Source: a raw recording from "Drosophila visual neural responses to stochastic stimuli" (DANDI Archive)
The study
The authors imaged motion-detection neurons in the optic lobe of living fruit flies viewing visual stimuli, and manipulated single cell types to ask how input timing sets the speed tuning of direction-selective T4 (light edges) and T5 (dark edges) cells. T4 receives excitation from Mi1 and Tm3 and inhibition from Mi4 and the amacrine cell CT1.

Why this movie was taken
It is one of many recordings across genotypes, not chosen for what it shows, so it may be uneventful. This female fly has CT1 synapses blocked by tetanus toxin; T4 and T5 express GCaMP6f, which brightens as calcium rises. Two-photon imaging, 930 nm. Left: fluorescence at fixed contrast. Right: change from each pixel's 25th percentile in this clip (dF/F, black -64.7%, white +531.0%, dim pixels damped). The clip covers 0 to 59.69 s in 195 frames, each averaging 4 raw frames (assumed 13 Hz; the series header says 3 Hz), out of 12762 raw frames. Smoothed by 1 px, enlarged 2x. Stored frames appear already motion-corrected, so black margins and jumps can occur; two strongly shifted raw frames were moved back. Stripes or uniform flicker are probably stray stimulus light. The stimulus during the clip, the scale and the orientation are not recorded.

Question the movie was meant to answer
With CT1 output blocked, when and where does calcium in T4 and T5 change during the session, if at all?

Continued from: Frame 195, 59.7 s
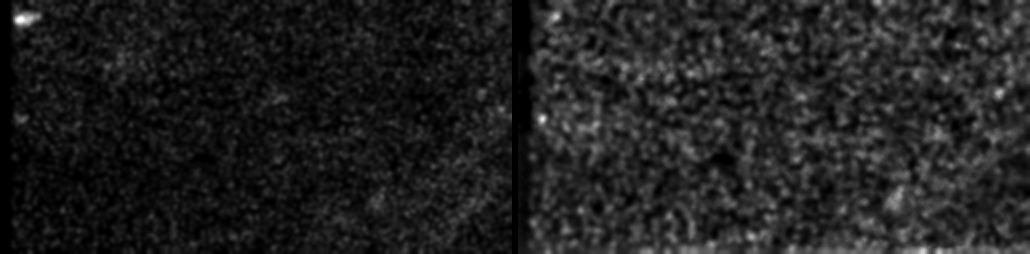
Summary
T4 and T5 neurons detect moving light and dark edges by combining inputs from neighbouring columns with different timing. Here tetanus toxin blocks CT1 output. Mi4 can still inhibit T4, but T5 loses its only inhibitory columnar input (PMC6338461). GCaMP6f shows mostly quiet neuropil interrupted by five episodes of raised calcium.

The first and clearest ran from 11.4 to 14.2 s: a broad front of processes lit and dimmed in turn as activity advanced to the oblique band of probable neurites. A weaker wave took the same direction at about 23.1 to 25.5 s. The third (33.2 to 36 s) began in processes beside the band and the fourth (46.2 to 49 s) in a group on that side of the field; both ran away from it to the far side. The fifth (from about 56 s) rose near the compact corner structure and faded mostly in place over about three seconds.

A uniform background, equal in bright and dim tissue and so probably stray display light, rose during episodes one, three and five and fell during two and four. Between episodes it was mostly steady and the cells were mostly quiet. Moving edges crossing a retinotopic map probably drove the waves: bright edges acting through T4, dark edges through T5.

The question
The movie answers this partly. With CT1 output blocked, calcium rises locally in five episodes beginning near 11.4, 23.1, 33.2, 46.2 and 56 s, in the neuropil between the compact structure and the oblique band. The frames from 11.4 to 13.5 s show the best travelling response; 46.5, 47.1 and 48.3 s show three steps of another. Frames at 18.5 and 52.6 s show near-rest calcium in bright and dark surroundings. The second episode is weak, and focus changes accompany parts of the third and fifth.

Other flies of the dataset support a visual cause. In one with a different CT1 manipulation the background light followed nearly the same course, and local calcium rose at about 12 to 14, 24, 33 to 35 and 45 s; a control fly also responded near 12, 24, 34 and 46 s. The control moved too much to compare amplitude or duration, so the movie cannot show what the block changed. It also cannot separate T4 from T5 directly or identify layers, and it covers only a small part of the session.

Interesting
1. Activity ran toward the oblique band in episodes one and two, then away in three and four, and within each pair the display light first rose and then fell. This is what a bright edge followed by a dark edge in one direction, then the same pair in the opposite direction, would produce. I am confident of the reversal and the light changes, less so of the stimulus. The stored stimulus sequence, with lobula plate layers mapped, would test it.

2. Responses to the two light changes differed in strength inconsistently: the dimming wave was weaker than the brightening wave in the first pair, yet the fourth episode held the brightest single site. T4 and T5 may differ in strength without CT1, since T5 has less inhibition left, but focus or adaptation could also explain it. Repeated bright and dark edges in blocked and control flies would separate these.

3. Thin processes beside the oblique band brightened in the first, third and fifth episodes, when the light was rising, but not clearly in the second or fourth, and outlasted the main group in the fifth. They could belong to neurites driven by bright edges, but focus changes keep my confidence low. Volumetric imaging with a structural marker would show whether they are active and whether CT1 affects their duration.

